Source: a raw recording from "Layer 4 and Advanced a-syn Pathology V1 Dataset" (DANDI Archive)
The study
Alpha-synuclein preformed fibrils, which seed Lewy-like aggregates, were injected into mouse primary visual cortex (V1), and neuronal calcium was imaged there in vivo months later. The collection covers layer 4 at 3-6 months and advanced pathology at 11-13 months.

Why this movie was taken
It is one of many runs, not chosen for what it shows. Live Scnn1a-Cre:GCaMP8s mouse 1965, V1, 4 months after injection; the file does not say whether it received fibrils or was a control. The run is labelled DG, read as drifting gratings; stimulus times are not stored. Two-photon imaging of GCaMP8s, targeted mainly to layer 4 excitatory neurons, which brightens when they fire; aggregates are not labelled. Left: fluorescence, fixed contrast. Right: same field, dF/F above each pixel's 30th percentile in this clip, 0% black to +104% white; fine speckle is noise and embossed edges are tissue motion. Raw rate 10 Hz, 4 frames averaged, so 0.4 s per frame; 150 frames, 0-59.6 s, an excerpt (raw frames 600-1199 of 1500). Averaging blurs fast events. Frames were rigidly aligned (up to 3 px) and smoothed; bleaching is uncorrected. Scale not recorded; the picture may be rotated or mirrored.

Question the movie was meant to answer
Which labelled neurons change in calcium signal during the visual stimulation run, when, how often, and how far together or separately?

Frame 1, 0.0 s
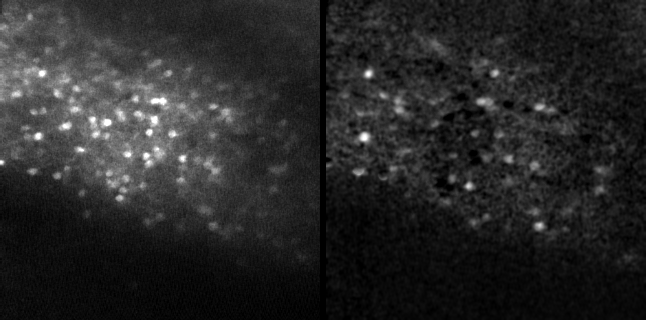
Excitatory neurons of mouse V1, mainly in layer 4, are being read out here through GCaMP8s, whose fluorescence rises when spikes let calcium into the cell body. From other work, these neurons receive strong input from the visual thalamus, combine it with recurrent excitation and local inhibition, and pass it to other layers; many prefer particular grating orientations or directions, so a grating should drive a subset. Alpha-synuclein is normally a presynaptic protein, and seeded aggregates could disturb this balance, but this animal's treatment is unknown and one run cannot show an effect of pathology.

Dozens of labelled somata lie in an oblique band within diffuse signal, probably neuropil plus out-of-focus cells. The band may reflect a tilted plane through curved cortex or uneven expression.

The clip opens mid-run with sparse activity already under way. Two neurons on one side of the band stand far above their own baselines, while perhaps a dozen others, scattered among quiet neighbours, are moderately raised. Several cells bright in raw fluorescence show little dF/F, so resting brightness, which also depends on expression, is not activity. Crescent-shaped signals at a few cells suggest tissue displacement. Whether the active cells share a stimulus or fire independently cannot be told from one moment.

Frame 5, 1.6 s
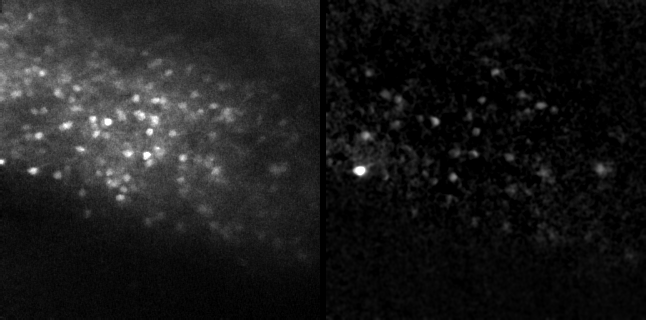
Activity passes from one small set of neurons to another rather than rising across the population. Between 0.4 and 0.8 s a neuron at the band's edge, near the two cells that were strongest at the start, jumps to the highest dF/F in the field and is still there at 1.6 s. It showed only a motion-like crescent before. Its whole soma now brightens, which a shift of tissue would not readily explain, so it probably fired a burst and kept spiking, since GCaMP8s signal otherwise decays within about a second.

Meanwhile the two initial leaders fade over successive frames, as expected when firing slows and calcium is cleared. Several cells along the lower edge also fade, while a mid-band neuron rises moderately from 0.8 s.

Between 1.2 and 1.6 s the diffuse signal drops across the band, perhaps because shared neuropil activity fell, though a small focus shift could do the same. A change of grating could explain the turnover, but so could spontaneous firing.

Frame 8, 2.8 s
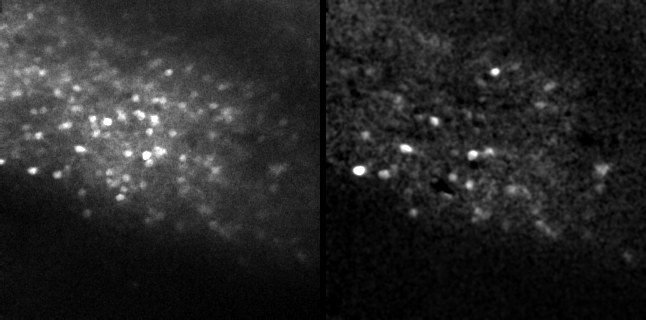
The active set is widening, with neurons joining at different moments rather than in one synchronous volley. By 2.0-2.4 s an upper-band neuron, the mid-band neuron noted earlier and a central neuron are all strongly raised, and they stay so through 2.8 s. Another lower in the band peaks around 2.4 s and then weakens. The sharpest onset comes last: between 2.4 and 2.8 s a neuron on the same side as the edge neuron goes from modestly raised to near the top of the dF/F range, so it probably fired a burst. A lower-edge neuron that had faded since the start climbs again by 2.8 s. The edge neuron that led before remains very bright, so it has probably kept firing for about 2 s.

A dark crescent beside the central neuron shows some displacement, but its whole soma brightens, so firing probably dominates.

Diffuse signal partly returns between 1.6 and 2.0 s, consistent with renewed shared neuropil activity. Staggered onsets could reflect different tuning, different phases of a drifting grating or recurrent input; without stimulus times, these cannot be separated from spontaneous firing.

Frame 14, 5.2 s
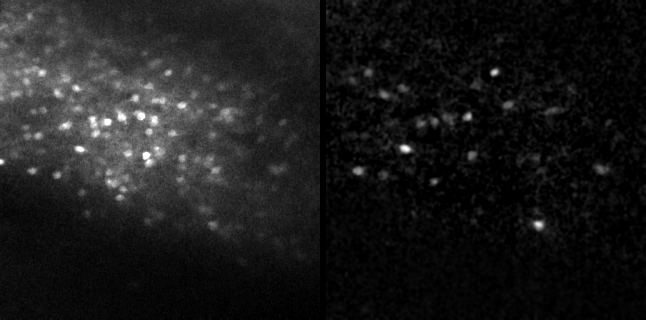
The active neurons now separate into sustained and brief responders. An upper-band neuron and one on the same side as the edge neuron stay strongly raised throughout, implying continued spiking, since one burst should decay sooner; the upper-band neuron weakens only near the end. The edge neuron fades steadily after 4.0 s, probably as firing slows and calcium is cleared.

Other neurons respond briefly: the lower-edge neuron that was climbing at 2.8 s peaks at 3.2 s and is dim by 4.4 s. A nearby cell rises by 3.6 s and fades by 5.2 s, though dark displacement patches beside it make its size uncertain. Far along the lower edge, another neuron jumps at 4.8 s and stays bright at 5.2 s, while a mid-band group rises modestly.

Diffuse signal drops at 3.6 s, recovers at 4.0 s and drops again at 5.2 s while several somata stay bright. The resting pattern of somata is unchanged through the dip, so a brief loss of shared neuropil activity explains it better than a focus shift. Different tuning could explain the mixed durations, but stimulus locking remains untested.

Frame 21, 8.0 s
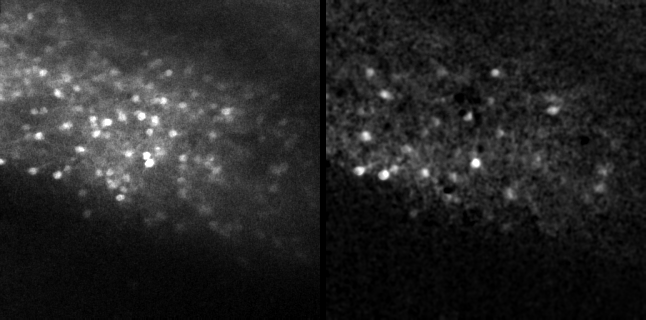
The network passes through a lull, then a largely different set of neurons becomes active. From 5.6 to 6.4 s most of the earlier somata fade, including the far lower-edge neuron, now a brief responder. The sustained upper-band neuron and one other soma decline more slowly, so they probably kept spiking at a lower rate.

By 7.2 s a central neuron, tightly paired with a bright neighbour, has become active, and it strengthens through 8.0 s. Several lower-edge neurons join later, one rising sharply only between 7.6 and 8.0 s; another, raised at 5.2 s, fades and then returns, suggesting repeated bouts of firing.

Diffuse signal falls during the lull and is raised again by 7.2 s. This could reflect shared neuropil input, but dark patches beside somata from 7.2 s show that displacement also contributes. The strongest neurons far exceed this common change, so cell-specific firing probably dominates there. A stimulus gap followed by a new grating would fit, as would a spontaneous network fluctuation.

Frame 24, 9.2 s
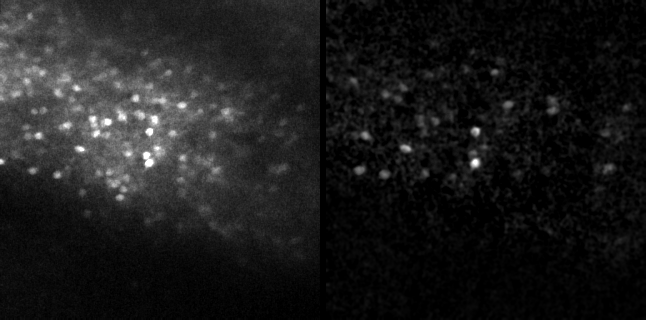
The active set turns over again, now around one persistent neuron. The central neuron paired with a bright neighbour stays near the top of the range through 9.2 s, about 2 s after it became active, so it has probably kept spiking. The lower-edge neurons that were strong at 8.0 s fade step by step, as do several upper-band cells, consistent with slowing firing and calcium clearance.

Three others move the opposite way. A mid-band neuron strengthens from 8.4 s, another on the far side of the persistent cell rises modestly from 8.4 s, and a third, a short distance from that cell, appears at 8.8 s and is the second strongest by 9.2 s. These staggered onsets argue against one common trigger acting with equal delay.

Diffuse signal eases, then drops sharply between 8.8 and 9.2 s, from reduced neuropil activity, a focus shift or both. The last riser brightens against that drop, which favours its own firing. Different tuning or local recurrent input could explain it.

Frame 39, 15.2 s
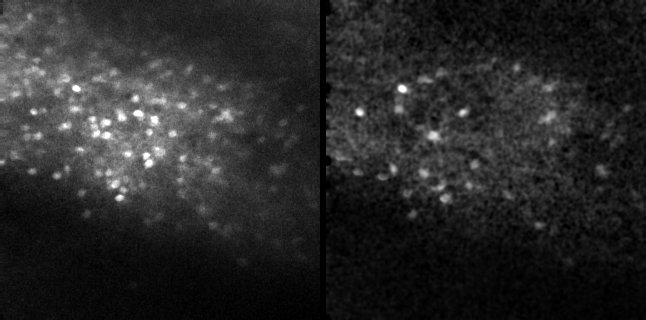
The network keeps handing activity from one small set of neurons to another, with overlapping bouts of several seconds. The persistent central neuron fades by 10.4 s, when its close neighbour is about equally raised, and both have largely faded by 13.2 s. An upper-band neuron far from this pair switches on by 10.4 s and stays bright through 13.2 s. The edge neuron that led at 0.8-4.0 s climbs again to a peak around 12.0 s and then declines, while a lower-cluster cell peaks near 11.6 s. The longer bouts outlast calcium clearance after a single burst, so spiking probably continued.

A second upper-band neuron is strong by 13.2 s, is highest at 14.0-15.2 s, and another cell strengthens gradually from 12.0 s. Two mid-band neurons become prominent by 14.4 and 15.2 s respectively.

Diffuse signal collapses at 9.6-10.0 s and again at 13.6 s, each about 4 s after the previous floor at 5.6-6.4 s, then is high at 15.2 s. This spacing begins to look periodic, as successive gratings would produce, but three floors are few. Crescents along the lower edge at 15.2 s show displacement too, so weak rises there are uncertain.

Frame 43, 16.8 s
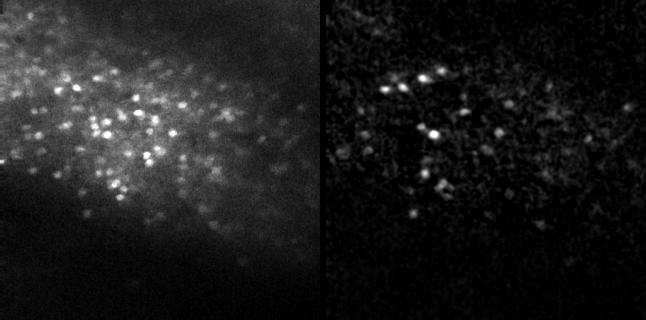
Several neurons brighten almost together, but the imaged tissue moves at the same moment, so recruitment and displacement are mixed. Between 15.2 and 15.6 s two neighbouring upper-band cells brighten sharply beside one already strong, while the mid-band neuron reaches the top of the range and a lower cell strengthens. A fourth neuron in the upper-band row joins at 16.0 s and is bright by 16.4 s. The strong cell on the near side of the band fades as they rise.

From 15.2 s the resting pattern of somata changes: some cells gain and others shrink or darken, without matching sideways movement, and the earlier pattern has not returned by 16.8 s. The plane has probably shifted slightly in depth, bringing some somata into better focus. Axial shifts of several microns occur in awake mice and change apparent calcium signals [PMC7318612].

The rises far exceed the diffuse change, so firing probably contributes, but their shared onset is weak evidence for common thalamic or recurrent drive. Diffuse signal has dropped by 16.8 s. Tuning in mouse V1 clusters only weakly with distance [PMC4974656], so one co-active row would not establish similar preference anyway.

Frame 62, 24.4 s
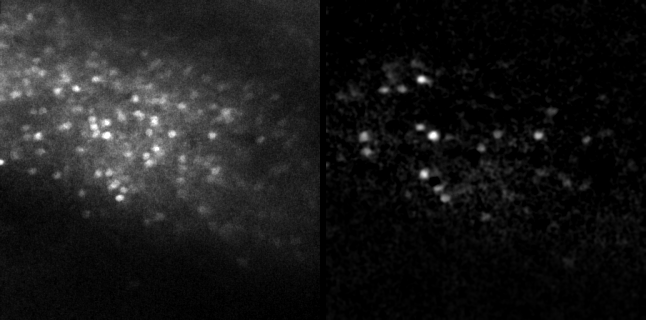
The same cells stand out for about 8 s, but a lasting tissue displacement probably supplies much of this apparent persistence. The changed pattern of somata holds throughout, with some neurons brighter than before and others, including both central cells and the edge neuron, at or below baseline. Even when diffuse signal is absent at 17.6 s, the mid-band neuron and its companions keep roughly half of their dF/F, as expected if better focus has raised their floor.

Firing still shows as changes on that floor. The lower cell and two upper-row cells fall at 17.2-18.0 s and climb together by 19.2-19.6 s; the lower cell dips near 21 s and peaks again at 22.0-22.8 s. The mid-band neuron is near the display ceiling, so its changes are partly hidden. A cell across the band is strong at 19.2 s and weak by 20.8 s, one lower-cluster neuron fires briefly around 21.2 s, and two others peak near 22.0 s and decline by 24.4 s.

Diffuse signal is lowest at 17.2-18.4 s and again at 24.0 s. Repeated drive to these cells fits the data better than ten seconds of unbroken firing, though sustained excitation cannot be excluded.

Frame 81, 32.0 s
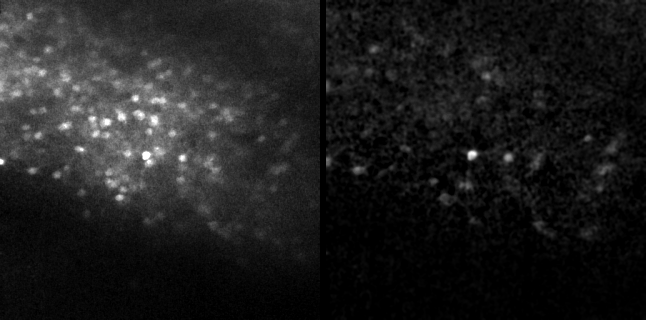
The apparent core breaks up as the tissue returns toward its earlier plane, the field falls into a deep lull, and different neurons then lead. The mid-band neuron declines from 24.4 s through 28.0 s alongside the upper-row and lower core cells. The former pattern of somata returns over about 24.8-26.0 s, so part of this shared, gradual loss is probably loss of focus rather than tapering firing. A close neighbour of the mid-band neuron instead rises by 26.0 s and peaks again at 28.0 s. A lower-edge cell peaks near 25.2 s.

The far lower-edge neuron that fired briefly at 4.8 s fires another short bout at 28.8-29.2 s, so brief responses recur in the same cell. Diffuse signal is high at 28.0 s but almost gone from 29.6 to 30.8 s. The somata keep their arrangement through this lull, which favours reduced shared neuropil activity over a focus shift.

The close neighbour of the central neuron that persisted at 8-9 s stands out at 29.2-29.6 s, dims by 30.0-30.4 s and is very bright at 31.6-32.0 s; it probably fired in renewed bouts. A stimulus gap or brain-state change would fit the lull.

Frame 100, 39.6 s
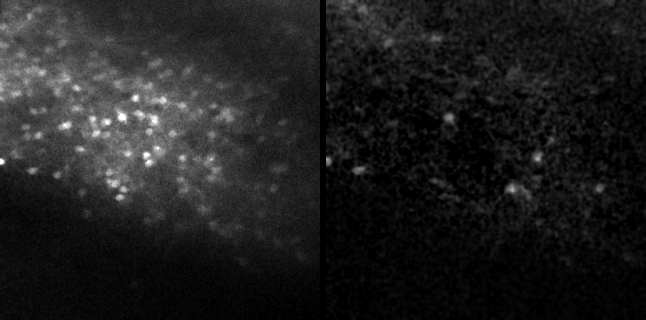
The network keeps changing its leading cells, with familiar neurons returning between near-silent gaps. The neuron that leads at 32.8-33.2 s is the edge neuron that dominated the opening seconds, and three clustered lower cells are also raised. The central pair swaps order: the neighbour, leading at 32.0 s, fades, the neuron that persisted at 8-9 s is stronger at 34.4 s, and the neighbour is ahead again at 34.8 s, so the two fire on separate schedules.

At 35.6-36.0 s, as diffuse signal becomes high, an upper-band neuron stands out, but by 37.2 s it has faded. Two well-separated lower cells then lead; one is the far lower-edge neuron, in its third short bout after 4.8 and 29 s. The edge neuron declines unevenly until 37.2 s, which suggests continued or repeated spiking.

Diffuse signal nearly vanishes at 33.6 s and again at 37.6-38.4 s, when only fragments exceed baseline. With the floor at 29.6-30.8 s, these gaps are about 4 s apart. The somata keep the same pattern in raw fluorescence, so real drops in firing and neuropil activity are more likely than focus shifts. By 39.6 s the edge neuron and four others are raised. Stimulus gaps would fit the spacing.

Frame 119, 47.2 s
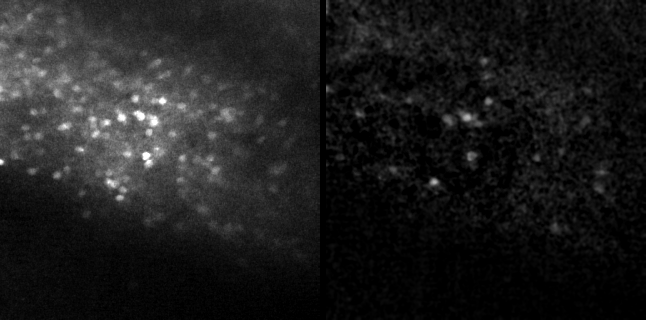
The network alternates between near-silence and brief recruitment, each time led by a largely different set of neurons. At 40.8 s the edge neuron and a mid-band cell remain raised, joined by an upper neuron and by the cell that was second strongest at 9.2 s. By 42.0 s these have mostly faded, and only a few cells on the opposite side of the band stand out.

From 42.4 s the lower-cluster neuron that peaked at 4.0 and 11.6 s fires a strong new bout, and at 43.2 s two closely spaced upper-band cells join it, together with diffuse signal. The upper cells then decay unequally, the initially weaker one outlasting its neighbour at 44.8 s, so they probably fired on different schedules. Near-silence at 44.8-46.0 s gives way to a compact mid-band group, which stays raised at 47.2 s as the lower-cluster cell and a central cell return.

Diffuse floors at 41.2-42.0 s and near 45.2 s continue the spacing of roughly 4 s seen since 29.6 s. The somata keep their arrangement in these floors, so a focus rhythm is unlikely. Successive gratings driving differently tuned cells would fit; a brain-state rhythm remains possible.

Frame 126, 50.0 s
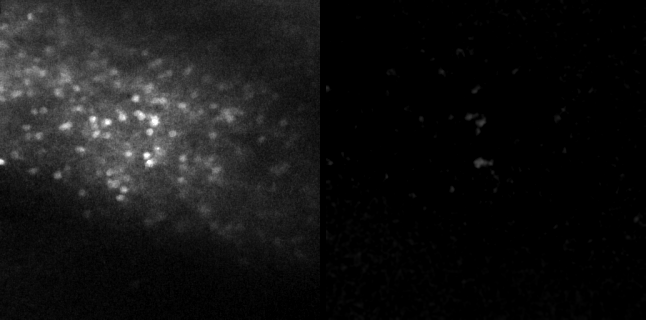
The network finishes another recruitment bout and falls back to near-silence. The compact mid-band group and the lower-cluster cell stay raised through 48.0 s while diffuse signal is high. Two adjacent lower-edge neurons join late, the larger signal growing sharply between 47.6 and 48.0 s and then dimming stepwise until it is lost by 49.6 s, as expected of brief firing followed by calcium clearance. The strongest mid-band cell remains clear at 49.2 s, so it probably kept spiking. An upper-band cell also appears at 49.2 s against the falling diffuse signal, but is nearly gone by 50.0 s.

At 50.0 s only weak patches remain in the mid-band group and at the central neuron that persisted at 8-9 s. Their fragmented, elongated shapes could partly reflect displacement. This floor, at 49.6-50.0 s, falls about 4 s after the last, the sixth in a series of evenly spaced floors since 29.6 s. Regular grating presentations fit this best, and a slow brain-state rhythm is less natural at so steady a spacing. Focus is an unlikely cause, since the pattern of somata in this floor closely matches that of earlier ones.

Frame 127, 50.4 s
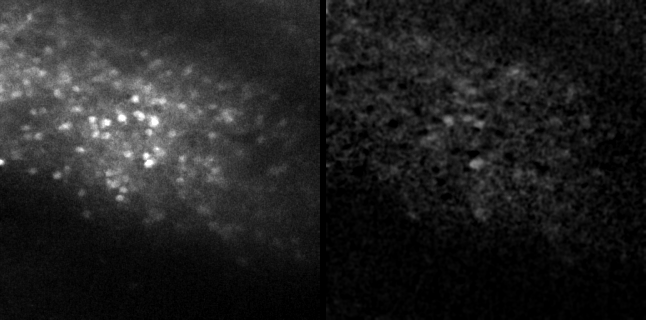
The lull breaks abruptly as shared signal returns across almost the whole band within 0.4 s, while only a few neurons rise clearly above it. The central neuron that persisted at 8-9 s strengthens to become the most obvious soma. A mid-band neuron beside the recently active group, barely above baseline at 50.0 s, joins two already weakly raised members, so it has probably begun firing.

The diffuse rise fits thalamic and recurrent input re-engaging the labelled dendrites and axons in the neuropil. Many soma-sized spots stay at or below baseline within it, including the close neighbour beside that central neuron. These could be silent cells surrounded by active neuropil, but a slight sideways shift would also darken somata against a brighter background, so the modest somatic rises need caution.

The quick return resembles earlier recoveries and comes on the same roughly 4 s schedule. It fits a new grating starting, but cannot confirm one without stimulus times.

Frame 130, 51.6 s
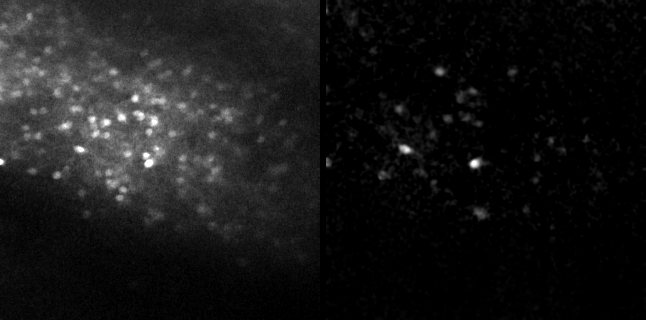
The network narrows from a shared rise to a few strongly active neurons. The central neuron that persisted at 8-9 s climbs to the top of the field by 51.2 s and stays there at 51.6 s, so it has probably kept spiking in a second long bout. The upper-band cell that appeared at 49.2 s and a weaker cell on the same side brighten at 50.8 s and persist, fading. Another neuron first stands out at 51.2 s, then grows into the second strongest by 51.6 s; it is one of the two sustained responders of 2.8-5.2 s. The mid-band group stays only weakly raised and fades slightly.

Diffuse signal falls stepwise from 50.4 s and is almost gone at 51.6 s. The two leaders brighten against this fall, which favours their own firing over shared neuropil light. A brief broad drive followed by selective firing, perhaps shaped by inhibition, would fit.

This collapse comes only 1.6 s after the 50.0 s lull. It is an extra drop off the roughly 4 s schedule, so shared signal is not set by one regular cycle alone.

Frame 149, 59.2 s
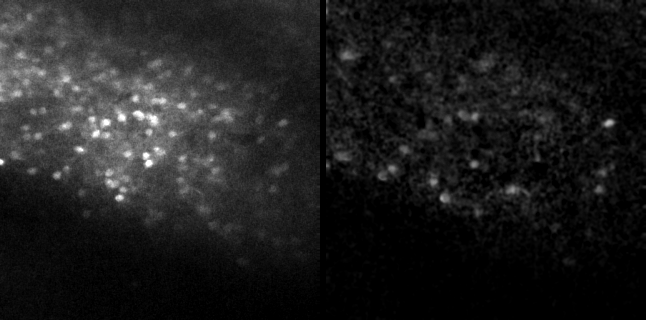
The network keeps two neurons active through changing shared drive, then spreads activity to others. The central neuron that persisted at 8-9 s and the second leader remain very bright at 52.8 s and stay above baseline even in the deep lull at 54.0 s. They then diverge: the second leader is the stronger at 54.8-57.2 s, whereas the central neuron regains the lead at 58.0-58.4 s. Persistence beyond calcium clearance implies continued or repeated spiking on separate schedules.

Two other neurons fire briefly together around 53.2 s. The lower-cluster neuron that was strong at 43 s returns at 54.8 s, peaks near 56.0 s and weakens. By 59.2 s a neuron at the band's far end leads, with several lower-edge cells raised. Curved signals and dark patches there show displacement, so the weaker rises are uncertain.

Diffuse signal nearly vanishes at 53.6-54.4 s, recovers within 0.4 s, then stays low from 56.8 to 58.0 s, deepest near 57.6 s. Both troughs fall on the roughly 4 s schedule seen since 29.6 s, despite the extra drop near 52.0 s. Regularly timed gratings are the likeliest cause, but stimulus times are needed to confirm them.

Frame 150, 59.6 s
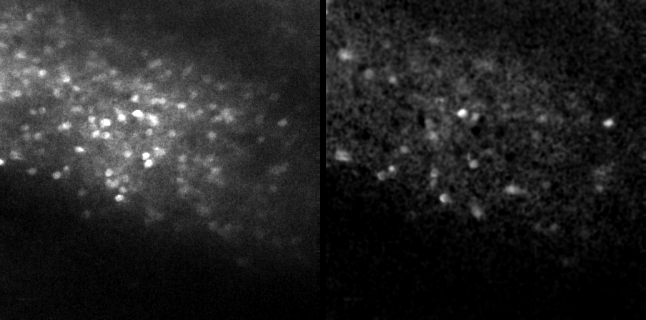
One mid-band neuron probably fires a strong burst as the shared signal returns. Its whole soma goes from modestly raised to near the top of the dF/F range within 0.4 s and also brightens in raw fluorescence; the same cell was strong around 14.4-16 s. The adjacent cell, slightly brighter than it at 59.2 s, rises no more than the diffuse signal around it, so the burst belongs to one neuron of the pair.

The far-end neuron stays bright, consistent with continued spiking, and an upper-band cell appears modestly. Lower-edge signals change shape and strength unevenly, making small changes there uncertain. Diffuse signal rises across the band, consistent with renewed neuropil drive.

The clip ends as it began, with sparse cells on separate schedules. Overlapping bouts, brief or lasting seconds, sit on shared lulls that recur about every 4 s, which would fit differently tuned neurons driven by successive gratings. Orientation preference and any effect of alpha-synuclein remain untested here.

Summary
Excitatory neurons of mouse V1, mainly in layer 4, combine thalamic, recurrent and inhibitory input. GCaMP8s reports their firing as calcium rises in their cell bodies. Throughout the clip, small, changing sets of neurons are active among many quieter labelled cells.

One set gives way to another from 0 to 5.2 s. After a lull at 5.6-6.4 s, a central neuron and several lower-edge cells lead by 8.0 s. From about 15.2 to 25 s a different-looking set stands out, but the pattern of somata changes over the same period and then reverts. The plane probably shifted in depth, so much of the seeming ten-second activity of the mid-band neuron and its companions is a raised floor, with repeated firing on top of it.

Shared diffuse signal, probably neuropil activity, falls to a floor about every 4.0 s: near 1.6, 5.6, 9.6, 13.6, 17.6, 29.6, 33.6, 37.6, 41.6, 45.2, 49.6, 54.0 and 57.6 s. A few extra dips fall off this schedule. Different cells often lead each recovery, and the same neurons return many seconds apart. At 59.6 s a mid-band neuron brightens sharply as diffuse signal returns.

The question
Largely answered, apart from stimulus identity. Of 125 tracked soma-sized spots, 68 show at least one clear bout and 34 show two or more, up to six; the typical bout lasts about 2.4 s. These counts include the displaced period, which inflates some. Outside it, 46 cells begin 85 bouts.

Cells are linked loosely. After local background is subtracted, the typical pair is uncorrelated, and neighbours often separate. Yet bout onsets gather in one part of the 4 s cycle, on average about 1.2 s after the diffuse floor. A component near 4 s also exceeds chance in five other runs from this and three other mice, so a shared stimulus schedule is the likely source. Grating identity, orientation preference and any effect of alpha-synuclein remain untested; so does the near-synchronous rise at 15.2-16.4 s, which coincides with the displacement.

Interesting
1. The 4 s cycle runs through most of the clip and explains over a third of the variation in diffuse signal. It probably marks grating presentation. Confidence is high that it exists, moderate that gratings cause it. Focus is an unlikely cause, because somata keep the same pattern in the floors. Align the full run with stimulus, pupil and running records.

2. Between about 15.2 and 25 s many somata gain or lose brightness together and later revert. Sustained firing there could be mistaken for altered excitability. Confidence is moderate to high that displacement contributes; how much is unknown. Use an activity-independent label to track depth, and exclude or correct this period.

3. The tightly paired central neurons lead at different times: one at 8.0-9.2, 34.4, 51.2 and 58.4 s, its neighbour at 2.0-2.8, 29.2 and 32.0 s. They could receive different thalamic inputs or local inhibition. Confidence is moderate, since their signals may mix. Extract neuropil-corrected traces, map both tunings and test connectivity with paired recordings.

